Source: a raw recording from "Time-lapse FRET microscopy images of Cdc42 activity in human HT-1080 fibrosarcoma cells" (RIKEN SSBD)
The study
Cells expressing Raichu-Cdc42 (11 recordings) or Raichu-Rac1 (8 recordings), one sensor per cell, were replated on collagen-coated glass for about 1 hour and filmed during spontaneous random migration.

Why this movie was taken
It is one of the Rac1 recordings, collected to relate local GTPase activity to edge movement; it was not chosen for any event. No stimulus or drug is recorded; 10% serum. Widefield, 60x oil. Left, grey: CFP + FRET (YFP) emission, the amount of membrane-targeted sensor, not activity. Right, same field and time: FRET/CFP ratio, reporting Rac1 activity, blue (1.40) through green and yellow to red (1.95); brightness follows sensor intensity, and very dim areas are black. Each panel is 123 µm wide, 0.329 µm per pixel. There are 121 consecutive frames; the interval is uncertain (archive 10 min; about 1 min inferred as more likely), so use frame numbers. Background was subtracted and channels smoothed; there is no bleaching correction, so slow whole-cell colour drift may be technical. Fine speckle is noise; ratios at dim edges or debris are unreliable.

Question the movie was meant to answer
How, if at all, does local Rac1 activity relate to protrusion and retraction of the cell edge?

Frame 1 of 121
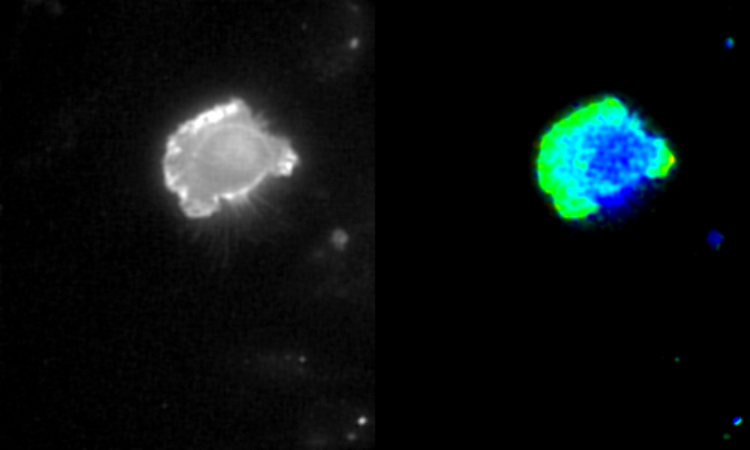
The cell is an HT-1080 fibrosarcoma cell spreading or migrating on collagen, and Rac1 is one of the switches that shapes its edge. In other migrating cells, exchange factors (GEFs) load Rac1 with GTP at the membrane, and active Rac1 drives the WAVE complex and Arp2/3 to build the branched actin that pushes lamellipodia outward. GAPs switch it off, and RhoA-driven myosin contraction often dominates where the edge withdraws. In Raichu-Rac1, GTP-loaded Rac1 binds a PAK fragment within the same molecule and raises FRET, so the ratio reports the local GEF-GAP balance. The movie asks whether that balance tracks edge protrusion and retraction, before, during or after the movement.

Rac1 activity is already unevenly distributed. It is higher along a broad, continuous arc of margin and in a small lobe on the opposite side, whose tip is highest, and lowest over the cell body and the edge between the arc's lower end and that lobe. Thin fibres extend from this low-activity edge, probably retraction fibres left as it withdrew, though filopodia are possible. Sensor-rich, ruffle-like membrane lines the arc and lobe, so both may be competing fronts; one frame cannot show which is advancing. The thick cell body blends membranes at several depths, so its low ratio is less certain.

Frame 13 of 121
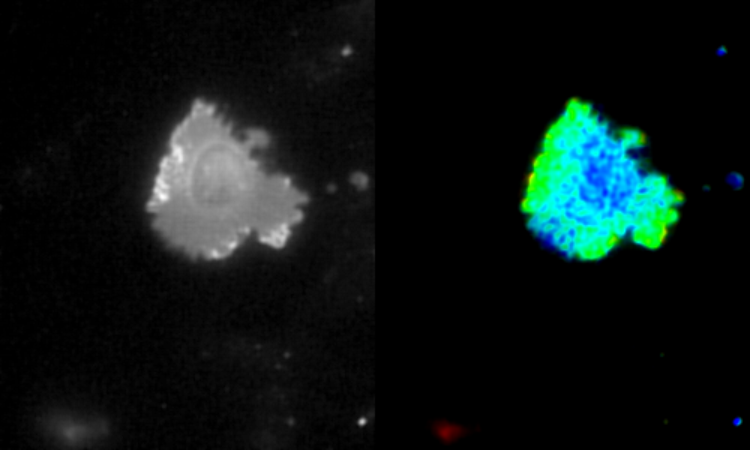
The cell is spreading while it repeatedly changes front, and Rac1 activity moves with the fronts. The small lobe with the highest activity at frame 1 was gone by frame 3, leaving a low-activity edge with fibres, so high activity did not make it last. The upper part of the arc then withdrew and fell low, while protrusions with high margins grew on the lower side, including part of the formerly quiet edge, and where the lobe had collapsed. By frame 7 the upper edge had re-extended with raised activity. The side of the old arc became a low-activity concavity, then filled out again with active, ruffle-like membrane by frame 13. The lower corner beside it has now dropped in activity and drawn back slightly.

Local GEF-GAP balance is therefore probably being reset within a few frames, perhaps as adhesions fail and contraction takes over. Which comes first, activity or movement, is not resolved. The flatter cell now shows its nucleus clearly.

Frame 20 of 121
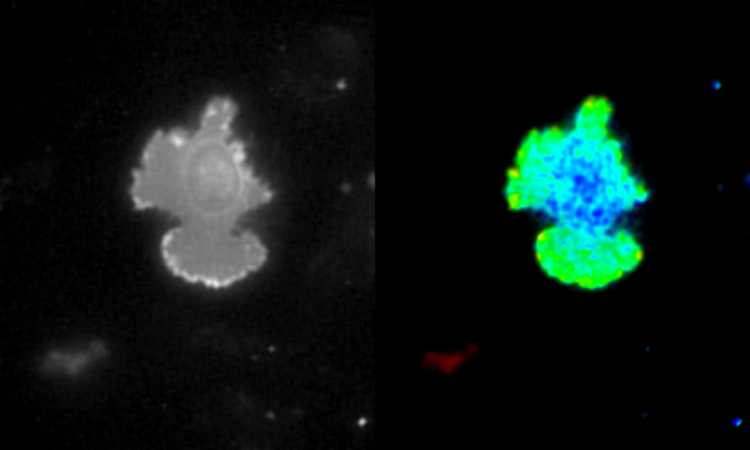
The cell is concentrating protrusion into a new front. The small active patch on its lower edge grew steadily into a broad fan, about 10 µm further out by frame 20. Rac1 activity is high across the whole fan, not just its rim, which fits sustained Rac1-driven branched actin growth. The flanks behind it withdrew, leaving a low-activity neck. The corner that was already low at frame 13 drew in first.

The neighbouring lower lobe lost the competition. Its activity fell across most of its width by frame 15 while it still reached out, with only the tip still high; by frame 17 it was a low, tapering remnant, and by frame 19 it was gone. Here the drop appears to begin before most of the withdrawal, probably as GAPs or loss of GEF input give way to myosin contraction, though thickening could lower the ratio too.

The cell is not yet polarised to one front: the side front stayed active, and the upper tip fell low, then sent out a new high-activity lobe from frame 18.

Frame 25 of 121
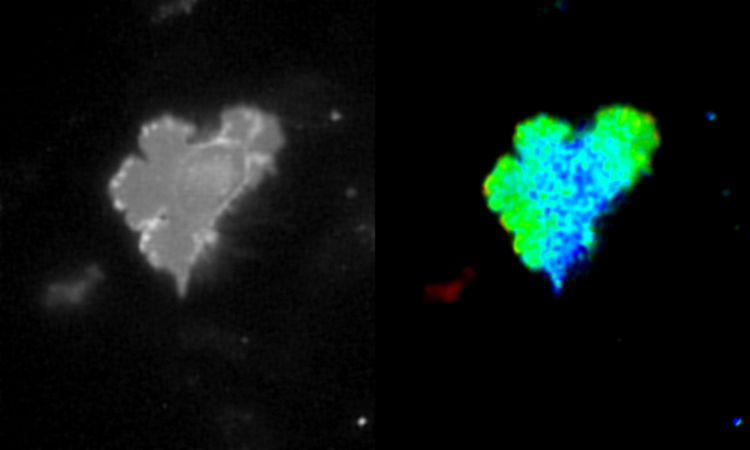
The cell is dismantling the lower fan and moving protrusion to the opposite end, so the fan noted at frame 20 was another transient front. Rac1 activity fell first on one side of the fan by frame 21, while its outline was nearly intact. That side then drew in as low activity spread inward, leaving a pointed tail by frame 25, probably held by a last adhesion, beside a flank with retraction fibres. The sensor signal stayed even there through the early drop, so thickening is a weaker explanation than true Rac1 loss followed by contraction.

At the upper end, a small sensor-rich fold appeared beside the nucleus at frame 21, and a new lobe grew there with an active rim. The rim peaked at frames 23–24 as the edge advanced; by frame 25 activity was high across a broad fan over 10 µm further out. The adjacent older tip fell low and withdrew, leaving a quiet cleft.

The side front and the fan's adjoining margin stayed active, so two fronts probably still compete.

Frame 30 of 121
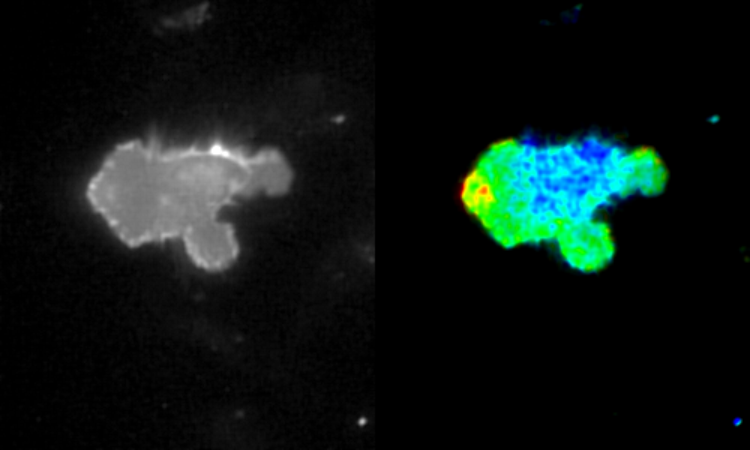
The cell is shedding two upper protrusions and making its side front dominant, though two smaller lobes still compete. The pointed tail pulled in by frame 26, leaving folded, sensor-rich membrane with low Rac1 activity. Beside it, on the formerly quiet flank, a small active bud appeared and grew into a rounded lobe by frame 30, with activity and outgrowth rising together.

In the upper fan, activity fell broadly by frame 27 while its outline was nearly intact; the edge broke up and withdrew by frame 30, leaving a low-activity margin with probable retraction fibres. The neighbouring upper lobe took the same course: its activity declined from frame 26, was low at frames 28–29 while still extended, and the lobe was gone by frame 30. Both fit Rac1 loss before contraction. Folds were already forming in the fan, so thickening could contribute there, but the neighbouring lobe had none. One part of the fan's rim stayed active and survived as a side lobe.

The side front absorbed its notches into a broad, active lamella and advanced about 7 µm. Its peak at frames 29–30 is doubtful: high-ratio debris reached that edge at frame 28 and may add signal.

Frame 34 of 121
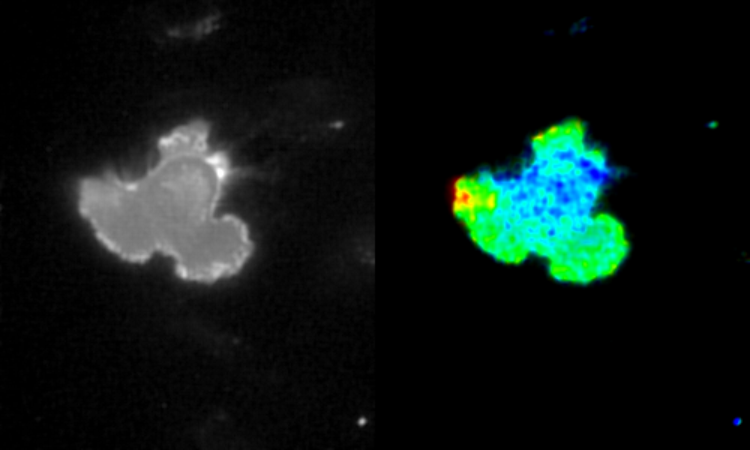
The cell is reshuffling its fronts again, so my frame 30 view that the side front was becoming dominant was wrong. Its upper flank lost Rac1 activity at frame 32 while still largely extended, became ragged at frame 33 and withdrew by frame 34, leaving a low-activity concavity with fine fibres. The upper side lobe also dimmed in activity at frame 31, then collapsed by frame 32 into a quiet tail and sensor-rich folds. Both again fit Rac1 loss before contraction, by about a frame.

New outgrowth arose on the formerly quiet edge over the nucleus, where activity and protrusion appeared together at frame 31 and reached about 6 µm out. Its membrane is folded and sensor-rich yet active, so folding alone does not force a low ratio. The lower lobe broadened from about 18 to 25 µm, its rim activity peaking at frame 33.

The remaining side corner keeps the highest ratio but barely advances; debris may contribute, or Rac1 activity there is not enough to drive protrusion.

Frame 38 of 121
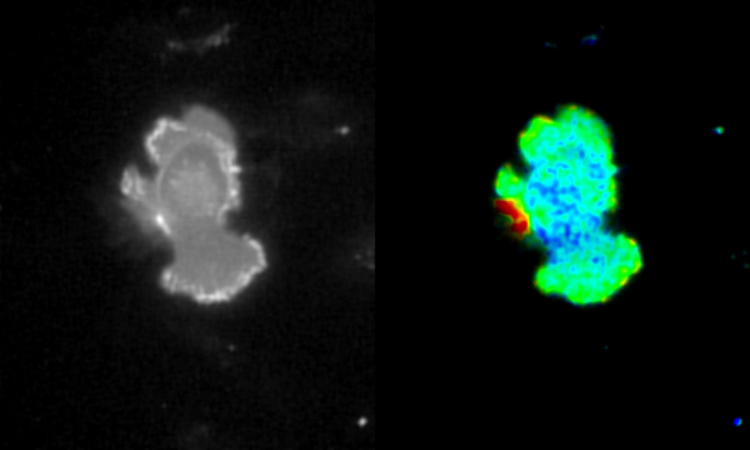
The cell is dismantling its old side front and becoming two-ended, with active fronts above and below a quieter waist. In the lower half of the side front, Rac1 activity began to fall at frame 35. By frame 36 it was low across most of that area, with a ragged margin but much of the outline still extended; by frame 38 it had collapsed into sensor-rich folds. This again fits Rac1 loss about a frame before contraction.

The highest-ratio corner breaks that pattern: it stayed high while carried inward by over 10 µm. Because the patch sits on dim membrane, attached debris now seems the likelier explanation, and I would not read it as Rac1 failing to drive protrusion. A small active bud remains beside it.

The upper fan added a smooth, active sheet, about 5 µm further out. Beside it, the low-activity, fibre-bearing flank regained activity from frame 36 and filled out with ruffle-like membrane. The lower lobe advanced about 7 µm and widened to roughly 35 µm, its rim active throughout. Opposing fronts probably now stretch the cell along one axis.

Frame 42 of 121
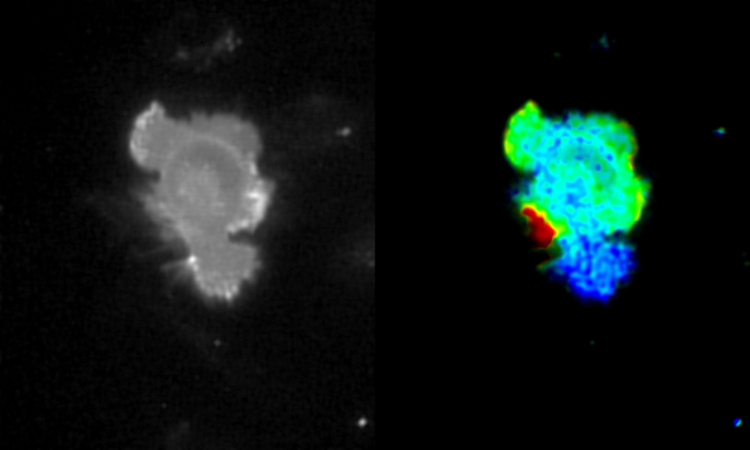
The cell is shutting down its lower front while outgrowth continues above, so the two-ended state I described at frame 38 was transient. The lower lobe still edged outward at frame 39. By frame 40 its Rac1 activity had begun to fall and most of its ruffles had faded, with the outline nearly intact. Activity was low across the whole lobe by frame 41, when the margin turned ragged. By frame 42 the lobe had narrowed from about 35 to 22 µm, although its tip had hardly withdrawn. The sensor signal stayed fairly even through the drop, which favours real Rac1 loss, probably followed by myosin contraction. The loss is sharply bounded at the neck, so it is regional.

The bud beside the debris also lost activity before withdrawing. Meanwhile the flank beside the nucleus became most active along its rim at frame 40 and reached about 10 µm further out by frame 42. The upper corner, also active, advanced about 5 µm. Between them, the top edge is now quieter, ragged and slightly withdrawn.

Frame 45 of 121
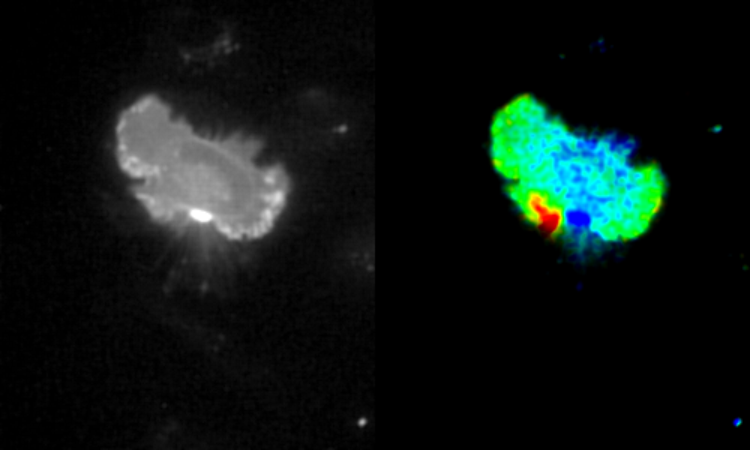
The cell completes the lower front's collapse and restretches between two other fronts. After Rac1 activity fell across that lobe at frames 40–41, the whole lobe snapped back by frame 43, leaving a compact, intensely sensor-rich clump against the cell body and a fan of retraction fibres. So Rac1 loss preceded the main withdrawal by two to three frames, and the sudden recoil suggests adhesions gave way under myosin tension. The clump's low ratio is uncertain because folded membrane or detector saturation could distort it.

The upper corner and the flank opposite kept active, ruffled margins, each moving about 5 µm outward. The quiet edge beside the suspected debris grew a small active bud from frame 43 and filled out by frame 45. Between the fronts, the upper lobe lost activity at its base and tip together at frame 44; the tip only looked spared because it started higher. The lobe then became low and ragged as it withdrew at frame 45, so loss and retraction largely overlap. The nucleus has changed from round to oval along the new axis, probably stretched by the opposing fronts.

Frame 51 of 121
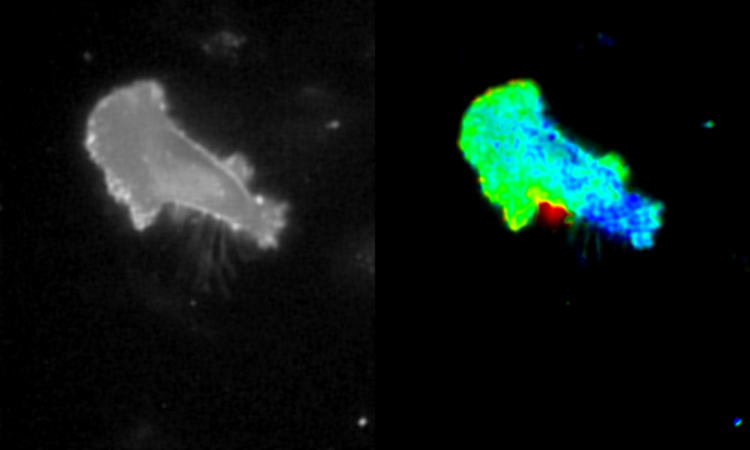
The cell is becoming polarised, with a broad Rac1-active front at the upper corner and a narrowing, low-activity tail opposite. The front keeps high activity, strongest along its rim, and advances about 10 µm sideways and 5 µm at the top, as expected of sustained Rac1-driven branched actin growth. The small bud beside the debris grows from frame 48 into a pointed, active extension of this front.

The opposite lobe stays active through frame 48. At frame 49 its ratio drops broadly while the outline is still rounded; by frame 50 only the margin is raised, and by frame 51 the lobe is low and jagged, narrowed from about 25 to 15 µm. Its tip has hardly moved, so adhesions probably still hold it against contraction. Rac1 loss again precedes most of the narrowing.

A bud on the quiet flank near this tail, visible at frame 50, is active by frame 51, so polarity is not yet secure. The bright membrane clump dispersed by about frame 49, and its extreme low ratio faded with it, which supports folding or saturation.

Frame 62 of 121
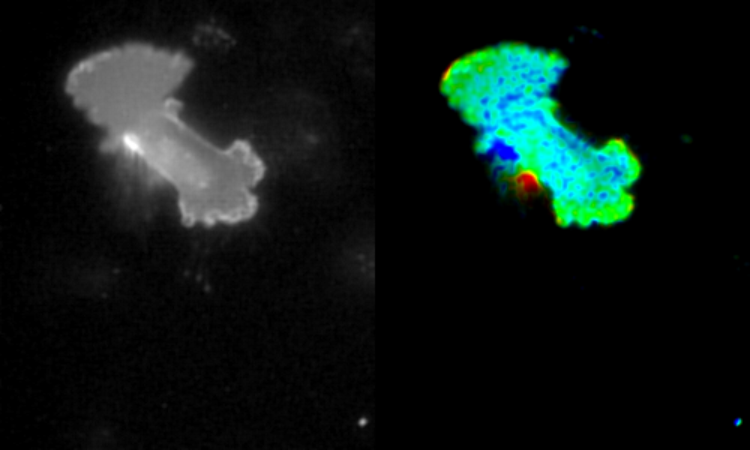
The cell again reverses a developing polarity: the tail I described at frame 51 recoiled and became a second front. By frame 53 its low-activity tip had snapped back into a sensor-rich clump, probably as adhesions failed under contraction. The active bud beside it survived, and Rac1 activity rose around the blunt end from frame 53. It peaked near frame 55, dipped by frame 58, then rose again as the end grew into two ruffled lobes with active rims by frame 62, each reaching about 4–5 µm further out. So this recovery began as soon as the tail had recoiled.

Meanwhile the broad front split. Its lower arm lengthened by about 8 µm up to frame 58, still active. Activity fell first along the side margin at frames 57–58, and by frame 60 low activity had spread through the arm, which was still extended and evenly sensor-filled. By frame 62 the arm had collapsed into a clump with retraction fibres, so Rac1 loss again preceded withdrawal. The upper part kept an active rim and advanced about 12 µm, although its interior is now quieter. The debris-associated patch stayed high throughout, supporting an artefact.

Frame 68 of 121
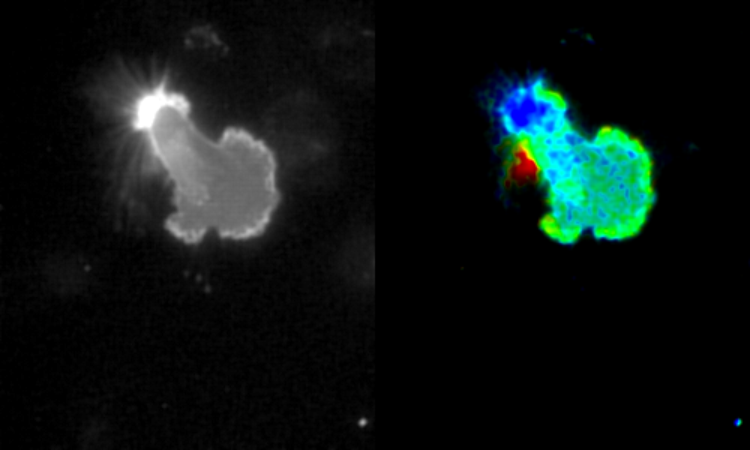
The cell gives up its upper front and consolidates protrusion at the opposite end, reversing direction again. Rac1 activity in the upper front, already quieter inside at frame 62, keeps falling from base to tip; the base and inner side look low by frame 63, while the outline is nearly intact and evenly filled with sensor. At frame 64 the outer tip is still high only because it started higher, and the margin is ragged; the tip is low by frames 65–66 as the front narrows. It recoils into a clump with retraction fibres by frames 67–68, about 20 µm in, probably as adhesions yield to myosin tension. Rac1 loss thus starts first, then overlaps withdrawal; the clump's own ratio is unreliable.

Activity across the lower front has been climbing since about frame 58, alongside the upper front's decline, and peaks at frames 63–65, before this recoil. Release of the upper front therefore did not start it; competition for limited GEF activity is one possibility. Its two lobes merge by frame 66 and advance about 5 µm. An active bud from frame 65 survives beside the clump, so the rear is not uniformly quiet.

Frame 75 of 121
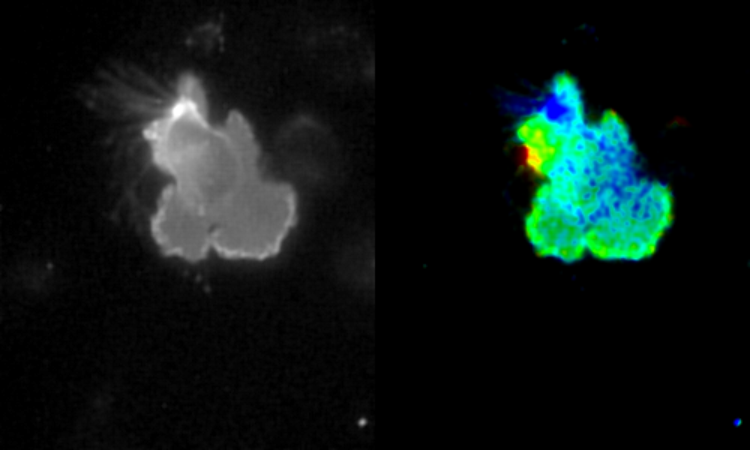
The cell extends its lower front but starts to dismantle one flank of it, so the consolidation I described at frame 68 did not hold. Both lower lobes keep raised Rac1 activity at their margins and advance about 6–7 µm, and the smaller one widens from about 13 to 19 µm, still separated from its neighbour by a cleft. In the larger lobe, activity declines from about frame 70 along the upper flank and, more weakly, in the interior, while the lower rim stays active. By frame 73 the upper flank is turning ragged; it draws in about 5 µm by frame 75, leaving a narrow remnant with an active tip. Loss starts before most of the withdrawal and involves the edge as well as the inside, although the thick cell body may lower the ratio there.

At the former rear, the membrane clump shrinks along with its low-ratio patch, consistent with unfolding. The bud beside it becomes a narrow extension about 5 µm further out. A new ruffled lobe appears from frame 73; its sensor signal confirms real protrusion, but nearby debris may exaggerate its activity.

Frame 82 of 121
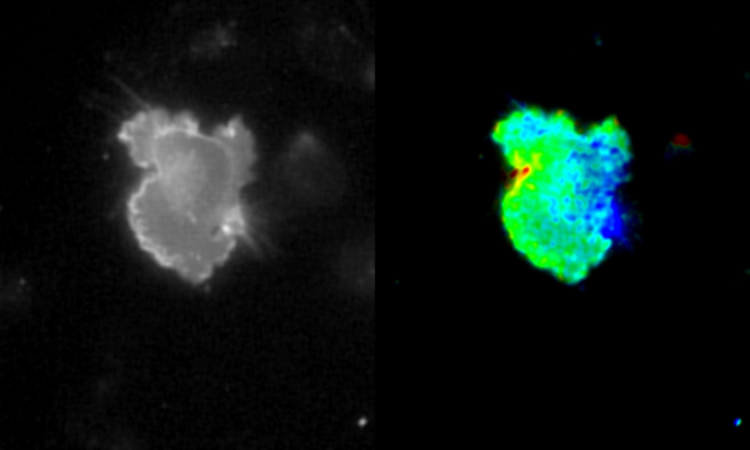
The cell is eliminating the larger of its two lower lobes, and the smaller neighbour takes over as the front, another local reversal. The larger lobe still reached out slightly at frame 76, but its rim activity weakened at frame 77. By frame 79 Rac1 activity was low across most of it and its ruffles had faded, although it stayed extended and evenly filled with sensor. Activity fell further as it became jagged and narrowed at frames 80–81. It recoiled about 15 µm by frame 82, leaving a low-ratio clump with retraction fibres. Loss again led the main withdrawal by several frames, probably until adhesions gave way to contraction.

The winning lobe dipped slightly in activity at frames 77–78, regained its earlier level by frame 79, before that recoil, and advanced roughly 8 µm with ruffled margins. It kept its activity rather than gaining any, which gives little support to competition for shared Rac1 activators. At the former rear, the narrow extension withdrew by frame 79 and the neighbouring ruffled lobe spread outward. Activity now grades across the cell, lowest on the recoiled flank.

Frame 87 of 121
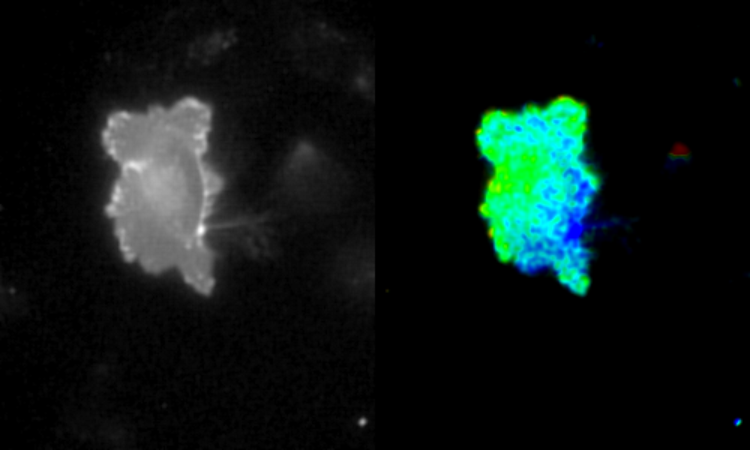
The cell is moving protrusion away from the flank that recoiled, so the takeover by the lower lobe I described at frame 82 did not last. The lobe beside the nucleus, already low in Rac1 activity along its side, lost its active tip by frame 84 while still fully extended. It became ragged with fibres at frame 85 and collapsed about 15 µm by frame 86, again fitting Rac1 loss followed by contraction and adhesion release.

Next to it, a small upper lobe pushed out from frame 84. Its rim activity peaked at frame 85, and it reached about 5 µm further out. The active side opposite the collapsed flank also advanced about 5–7 µm.

Activity fell in the lower lobe's inner half from about frame 84 as that side drew in, leaving a narrow extension with a modestly active tip; by frame 87 the adjoining margin is low too, so it may retract next. The membrane clump shrinks, probably by unfolding, and a weakly active bud appears on the collapsed flank.

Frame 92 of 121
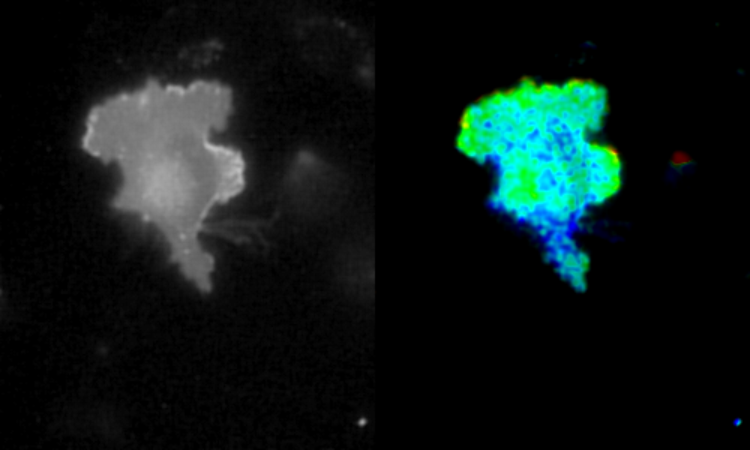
The cell is polarising again, with a broad Rac1-active front at its upper end and a narrow, quiet tail opposite. As suspected at frame 87, the lower lobe is lost. Low activity occupies its inner margin at frame 88 while the outer corner is still active; by frames 89–90 that corner has dropped too and become ragged, though still extended, and by frame 91 it has drawn in roughly 15 µm, leaving fine fibres. The tail tip hardly moves and is modestly active, so adhesions probably still anchor it against contraction.

The two upper lobes merge into one front, advancing about 6 µm with activity concentrated along its rim.

On the collapsed flank, the weak bud grows into a ruffled lobe about 7 µm further out. When barely protruding at frame 87, its activity was only average for the cell but already above the flank around it; it rose from frame 88 and peaked along the rim near frames 89–90. Activity and outgrowth therefore increased together, and this bud does not show which came first; ratios in so thin a bud are also uncertain.

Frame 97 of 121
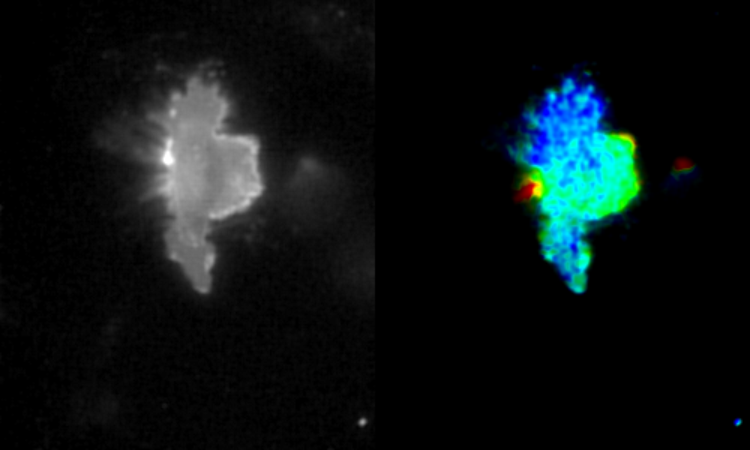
The cell is abandoning its broad upper front and shifting protrusion to the lobe on the right flank, so the polarity I described at frame 92 did not last. Rac1 activity fell across the upper front and most of its rim at frame 93, with the outline nearly intact. In the side arm it dropped further at frames 94–95, while the arm stayed extended and evenly filled with sensor but turned ragged. The arm narrowed to a spike at frame 96, then recoiled by frame 97 to about 25 µm inside its former tip, leaving a sensor-rich clump and fibres, probably as adhesions yielded to contraction. The remaining upper tip followed later: low by frame 97, narrowed but still extended, so it may retract next.

The flank lobe kept an active rim, advanced about 6 µm and widened from roughly 18 to 28 µm, largely before the recoil. The tail regained some activity and broadened from frame 96 instead of detaching. The very high ratio on the withdrawing side sits on dim membrane, so it is probably an artefact.

